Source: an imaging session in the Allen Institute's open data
# A picture that visual cortex registers and the mouse ignores

This mouse was paid in water for noticing when one photograph was replaced by another. For seven of its eight photographs it was almost perfect. When the eighth appeared, it usually ran on without a lick. Yet one of the neurons most strongly driven by the photographs, in its primary visual cortex, was devoted to that very picture, and fired each time the working mouse let the reward go by.

The mismatch also ran the other way. Just after the mouse had correctly reported a new picture, the cells for that picture nearly stopped answering it. In this patch of cortex, which cells fired was set by the picture. How hard they fired depended heavily on what the animal was doing, and neither guaranteed a decision.

## The circuit and the experiment

Excitatory neurons in layer 2/3 of primary visual cortex combine input from the layer below with local inhibition and feedback, and send the result to higher visual areas. Here 410 of them were imaged in one plane, 175 µm deep, in a five-month-old male mouse. They contained GCaMP6s, a protein that brightens after spikes and fades over about a second. The tangle of axons and dendrites between the cells, called neuropil, glowed too and gave a pooled measure of local activity.

The head-fixed mouse was free to run on a disc. A photograph flashed for a quarter of a second, every three quarters of a second, with grey in between; shaded bands in the figures mark the flashes. It repeated until it changed to another, and a prompt lick then earned water. Occasionally a flash was left out. The pictures, lettered A to H here, were familiar from 22 earlier sessions. The hour of task had five minutes of grey screen on either side, and the session ended with ten showings of a short film.

For 36 minutes the mouse ran, averaging 34 cm/s, and reported 87% of changes. Then it mostly stood still and reported only 25%. The neuropil began to brighten about 75 ms after a change, as expected for a visual response. Below, a cell's response means the fluorescence that a flash adds, after allowing for neuropil light and the afterglow of the previous flash. All measurements come from this one session in one mouse.

## 1. The ignored picture is clearly represented

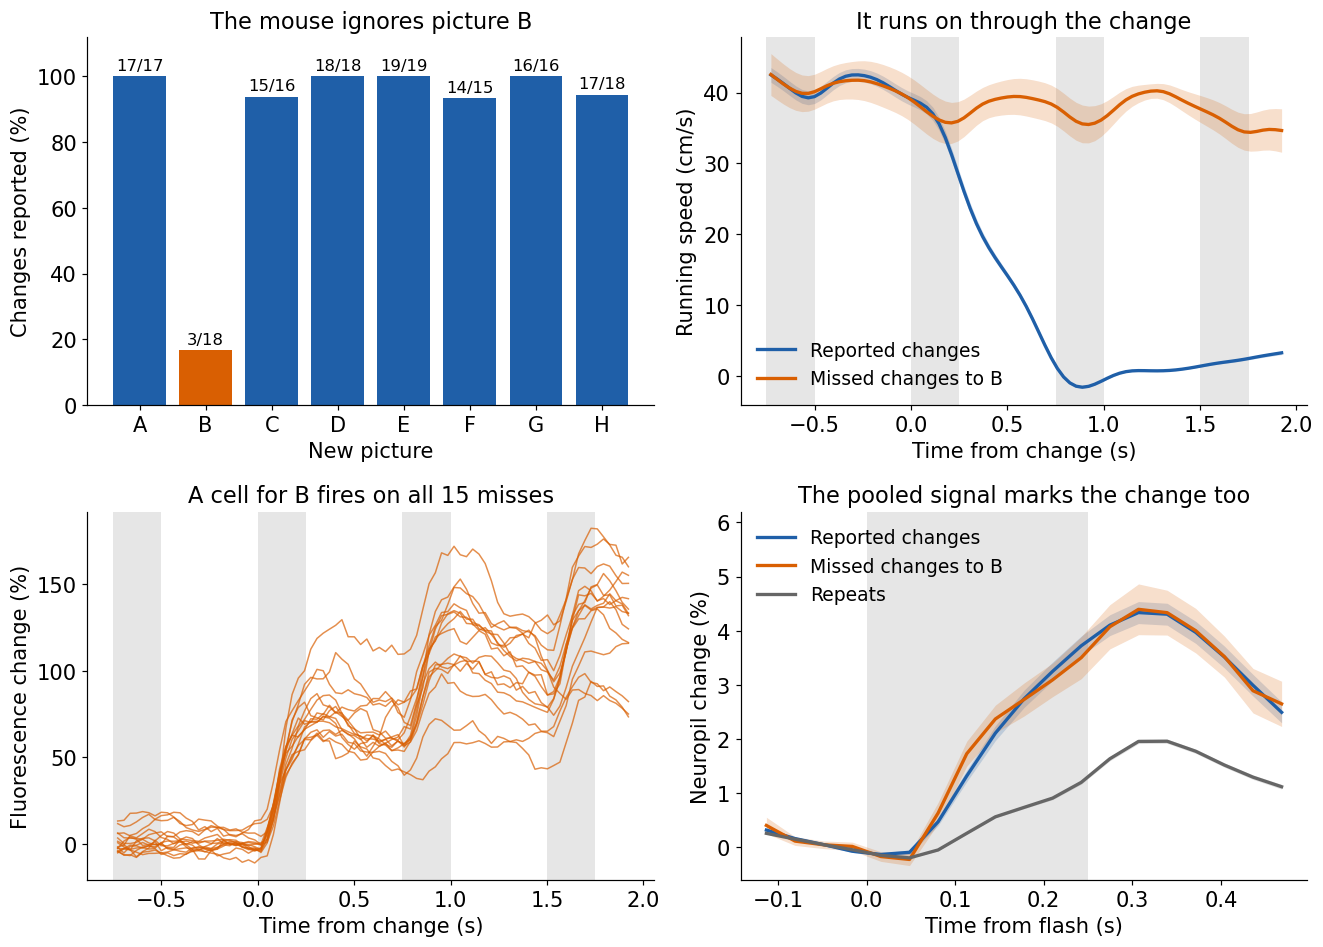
During the 36 working minutes, the mouse reported 116 of 119 changes to seven of the pictures, but only 3 of 18 changes to picture B. That is no better than its licking at sham changes, when the picture stayed the same (6 of 19). The misses were spread through the period and followed all seven other pictures, with ordinary running speed and pupil size. The failure was also one-way: the mouse reported 17 of 18 changes away from B.

The cortex had no such gap. Fourteen cells preferred B, at the low end of a range that reached 24 for other pictures. They included two of the five strongest picture cells in the field, which lay about 230 µm apart. Both fired on all 15 misses. A readout of the population, trained on other trials, named B on all 15, even when limited to the first quarter second. Licks on successful trials came at about 0.48 s, so the information was there in time.

The tissue also marked the change. The neuropil brightened by 4.1% on missed changes to B, by 4.1% on reported changes and by 1.6% on ordinary repeats.

Two results favour a weaker signal for B. Its missed changes set off detectable calcium events in a median of 6 cells, against 11 for reported changes. And the cells preferring B, taken together, answered a change only about 1.1 times as strongly as a repeat, against the usual 1.5, although the two strongest did brighten more (1.3 and 1.9 times). But neither weakness is special to B. Picture A recruited a median of only 4 cells and was reported 17 times out of 17. The cells for D showed no boost at all, and D was reported 18 times out of 18.

So the failure is not a lack of signal in this patch. One guess is that downstream circuits never learned to link B's cells to licking, and that the habit persisted because an ignored picture earns no reward to learn from. Another is that the mouse relied on a different part of the screen, where B is inconspicuous. This small field, which sees only part of each picture, cannot separate the two.

## 2. Ten cells supply half of the picture response

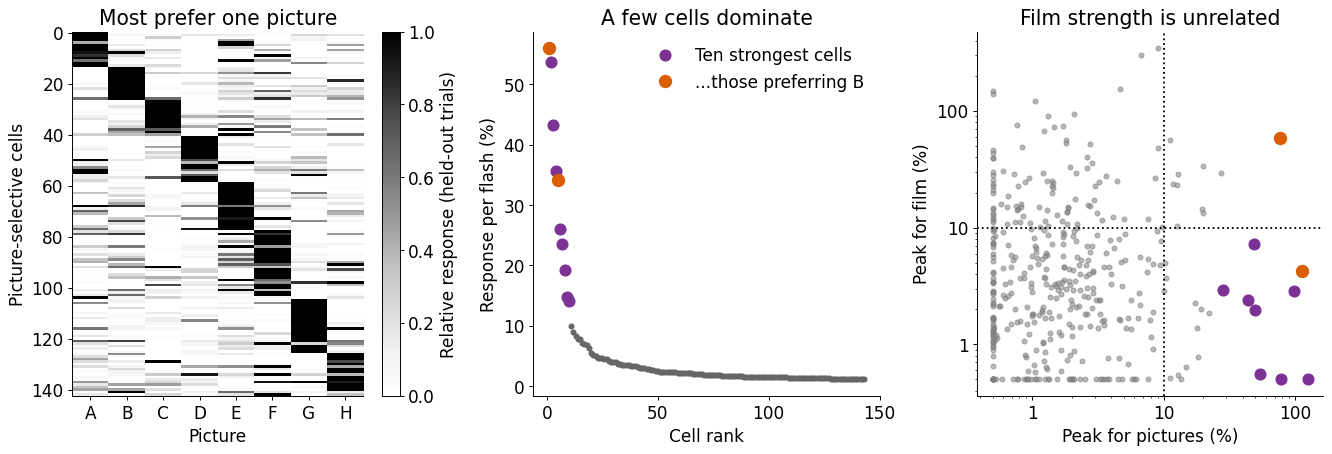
Of the 410 cells, 143 (35%) distinguished the pictures reliably and had a preferred response above 1% of resting brightness. Nearly 200 more showed fainter preferences and are not counted as selective here. The selective cells were narrowly tuned: the second-best picture typically drew 29% of the response to the best.

Their strengths were very unequal. The median selective cell gave 1.7% per flash. Only 21 cells exceeded 5%, and only ten exceeded 10%, the strongest averaging 56% over the hour. Those ten, about one cell in forty, supplied 51% of the selective cells' summed preferred response. The top cell produced a detectable event on 97% of the flashes of its picture.

The whole population identified the picture on 93% of held-out flashes, where chance is 12.5%. It did as well (96%) on the first flash after a change, when calcium lingering from earlier flashes cannot help. Over all flashes, the ten strongest cells alone managed 78%. The rest were not redundant noise, since the population still reached 80% without its top 21. Some of that weak signal may come from neighbouring fibres, because the neuropil alone also reached 80%.

Preferences were fairly steady. Of 139 cells that were selective in the first 18 minutes, 79% had the same favourite in the next 18. In the final 24 minutes, when the mouse mostly rested and responses were weaker, 57% did.

Other work has shown that a few highly responsive neurons suffice to represent a natural image (Yoshida and Ohki, 2020). In this task, familiar pictures recruit fewer excitatory cells than novel ones (Garrett and colleagues, 2020). The probable mechanism is a high firing threshold under strong inhibition, which lets only the best-matched cells respond vigorously. Whether training sharpened this particular population cannot be told from one day.

## 3. The film drives a largely different set of cells

The quiet majority was capable of much more. During the film, calcium events were three times as frequent as during the task, 5.1 against 1.7 per cell per minute. At some moment of the film, 104 cells had a repeatable peak above 10%, and the strongest exceeded 300%. Only 31 cells passed 10% for a picture, even counting the calcium that built up over repeats.

Ten cells belonged to both groups, close to the eight expected by chance. Across all cells, strength for the pictures said nothing about strength for the film (rank correlation 0.01). Nine of the ten dominant picture cells had no repeatable film peak above about 7%.

The dominant cells are therefore not simply the most excitable or best-labelled neurons. Their prominence probably reflects a good match between their inputs and one particular photograph. The film's larger recruitment need not be an effect of novelty, because it contains motion and many more scenes, and the pupil was wider while it played.

## 4. Responses nearly vanish while the mouse stops to drink

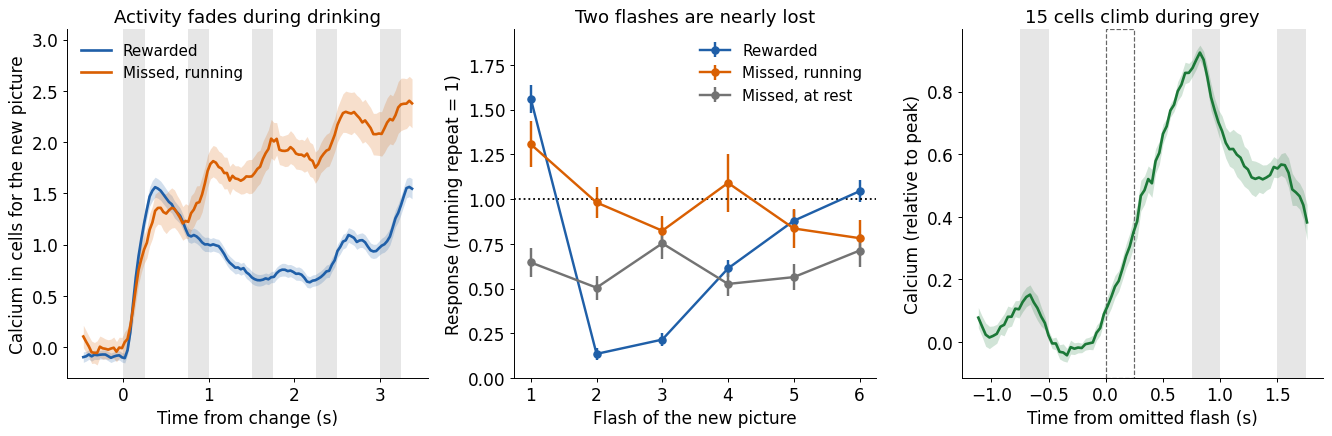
Take the response of a picture's own cells to an ordinary repeat, during running, as 1. On 117 rewarded changes, the first flash of the new picture drew 1.56. The second drew 0.13 and the third 0.21. That is about what the same measure gives when no picture is shown at all (0.17). The response recovered to 0.61 on the fourth flash and was back to normal by the sixth, as licking ended and running resumed. The drop was widespread, appearing in 111 of the 129 selective cells that preferred pictures other than B.

This looks like rapid adaptation to a repeated picture, but the missed changes show that adaptation is a small part of it. On 32 changes that the mouse ran through, the first three flashes drew 1.31, 0.98 and 0.82. Leaving out picture B, they drew 1.59, 0.80 and 0.75. The same sequence of flashes thus produced a collapse only when the mouse acted on it.

The eye stayed open and gaze was steady during drinking. The tissue shifted sideways by only about a micrometre on average, and unselective cells dimmed by just 3%, which argues against a loss of focus.

Reward itself is not established as the cause. On these trials the mouse braked from about 40 cm/s to a standstill within a second, and its pupil narrowed by about 9%. Sharp slowing for an unrewarded lick also cut the response, to 0.44. When an already resting mouse earned water, the next two flashes drew 0.54, against 0.66 after a miss, a difference within chance (p = 0.23).

The deepest suppression therefore came when a running animal stopped and drank. A plausible mechanism is a sudden withdrawal of the arousal and movement signals that support responses during running, perhaps with added inhibition during drinking. It should cost the mouse little, since the picture does not change again so soon.

## 5. Grey time builds up activity and provokes false reports

Most picture cells simply faded when a flash was omitted. Fifteen cells (4%) instead climbed through the gap and fell once the next picture arrived, as the right panel above shows. Matched sets of ordinary flashes yielded essentially no such cells. Two of the fifteen lay close enough to the strongest of them to be sharing its light.

These cells need not be predicting anything. Their climb began before the missing flash was due, and a small version occurred between ordinary flashes. Thirteen of the 15 were more active on the long grey screens than in the adjoining minutes of task, compared with fewer than half of other cells. The simplest account is that pictures inhibit them and grey releases them. Electrical recordings in this task likewise found firing that ramps through an omission without a break (Nitzan and Buzsáki, 2025).

The returning picture, though unchanged, was treated much like a new one. Its cells responded at 1.36 times the repeat level, close to the 1.48 for all real changes in the working period. The neuropil rose by 3.4%. The working mouse seems to have been fooled too. When it had not just been licking, it licked at 38 of 56 returns (68%), against 10% of ordinary repeats and 6% of the omissions themselves. Even B drew a lick on 6 of its 10 returns, so that picture did not simply prevent licking.

Recovery from adaptation could explain the boost after both a change and a gap, since in each case the responding pathway has had a rest. But a simple threshold on this signal cannot explain the decisions. The neuropil rise was the same whether or not the mouse licked, and the larger rise on changes to picture B was ignored.

## 6. Rest reweights the cells and brings out a slow rhythm

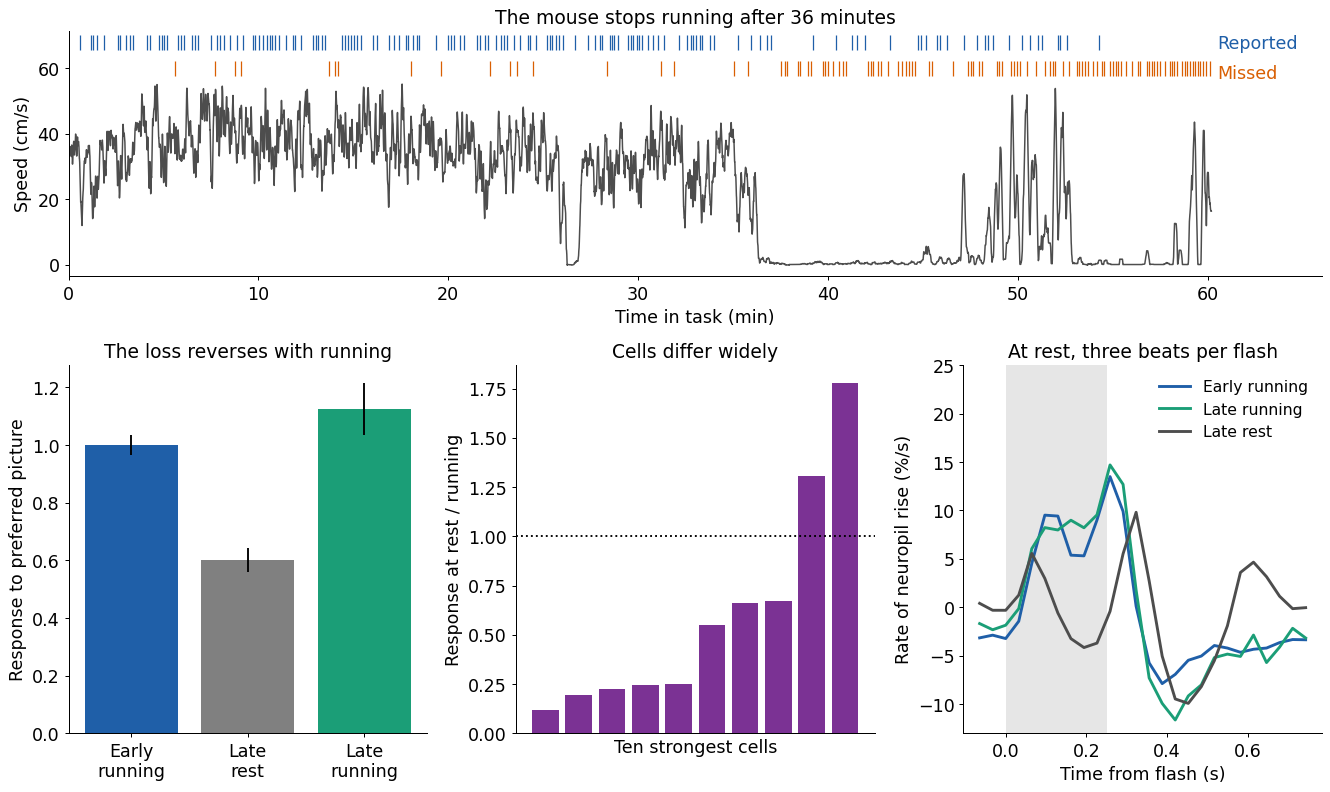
Once the mouse settled, responses to repeated pictures fell to 0.60 of their running level. Identification of the picture from the brightening on a single repeat, without the help of lingering calcium, fell from 73% to 34%. The first flash of a new picture suffered less, going from 100% to 91%. Bleaching or drift cannot account for this, because late bouts of running restored the response to 1.13 and identification of repeats to 68%.

Rest did not turn all cells down equally. Five of the ten strongest kept a quarter of their response or less, three kept roughly 55–65%, and two grew, by 1.3 and 1.8 times. These differences were repeatable between separate halves of the trials (rank correlation 0.87 among the 21 strongest cells). One of the five stayed weak when running resumed, so it may have been changing with time. A picture is thus carried by a differently weighted set of cells in the two states.

The timing of activity changed as well. During running, the neuropil rose throughout each flash, fastest at its start and end, and then decayed. At rest it rose in three separate beats, near 0.1, 0.3 and 0.6 s. The first two followed the picture's appearance and disappearance, but the last came in the middle of the grey interval.

Power at about 3–4.5 Hz was about five times that during running. The excess survived removal of the average flash response, so it was more than a fixed echo of the stimulus. Slower fluctuations grew almost as much, and the rhythm formed a modest peak near 3.7 Hz on top of this broad increase. It was absent during about three minutes of standing before a plain grey screen, even at similar pupil size. The rhythm appears to need both stillness and visual stimulation.

Running is known to raise visual responses in this layer, with accompanying changes in several classes of inhibitory neuron (Pakan and colleagues, 2016). Visual stimuli are known to evoke 3–5 Hz oscillations that reduce responses in this area (Einstein and colleagues, 2017), and familiar stimuli are effective triggers of oscillations near 5 Hz (Gao and colleagues, 2021). The beats here may be the same phenomenon, perhaps made by cycles of inhibition and rebound between thalamus and cortex. That is a guess, and the rhythm was resolved only in the pooled signal.

Stillness also came with a smaller pupil, a shifted gaze and an eye about 20% less open. Altered input to the retina could therefore explain some of the differences between cells. Even so, the population named the new picture on 89% of the late misses. The mouse largely stopped reporting changes that its cortex still conveyed.

## 7. Cells with the same preference are scattered and only loosely coupled

Selective cells more than 25 µm apart shared a favourite picture in 11–15% of pairs, depending on distance, close to the 13% expected by chance. Only near neighbours clearly stood out, at about 30% within 15 µm. At that spacing cell outlines touch or overlap, so shared light or one cell counted twice is a sufficient explanation. There was no sign of patches devoted to a picture.

Flash-to-flash fluctuations followed a similar pattern. Their correlation averaged 0.08 within 15 µm, 0.01 at 25–50 µm and 0.004 beyond 100 µm. These are low estimates, since removing neuropil light also removes real shared activity. Detected calcium events gave about 0.04 for well-separated pairs.

Well-separated cells with the same favourite did vary together a little while it was on the screen, with a mean correlation of 0.06, against 0.01 for cells with different favourites. Behaviour, time and brain motion accounted for only about a third of this. Most of the remainder followed the pooled neuropil signal, which could reflect either shared input or local connections. On a grey screen, cells sharing a favourite were hardly more correlated than other pairs (0.011 against 0.008, p = 0.08).

The cells for a picture thus behave like scattered neurons that rise and fall with the surrounding tissue while their picture drives them. They show little sign of being a tight group that ignites by itself, although slow calcium signals could miss brief joint firing. Together they give a dependable account of which picture has appeared. Whether that account becomes a lick seems to be settled elsewhere.

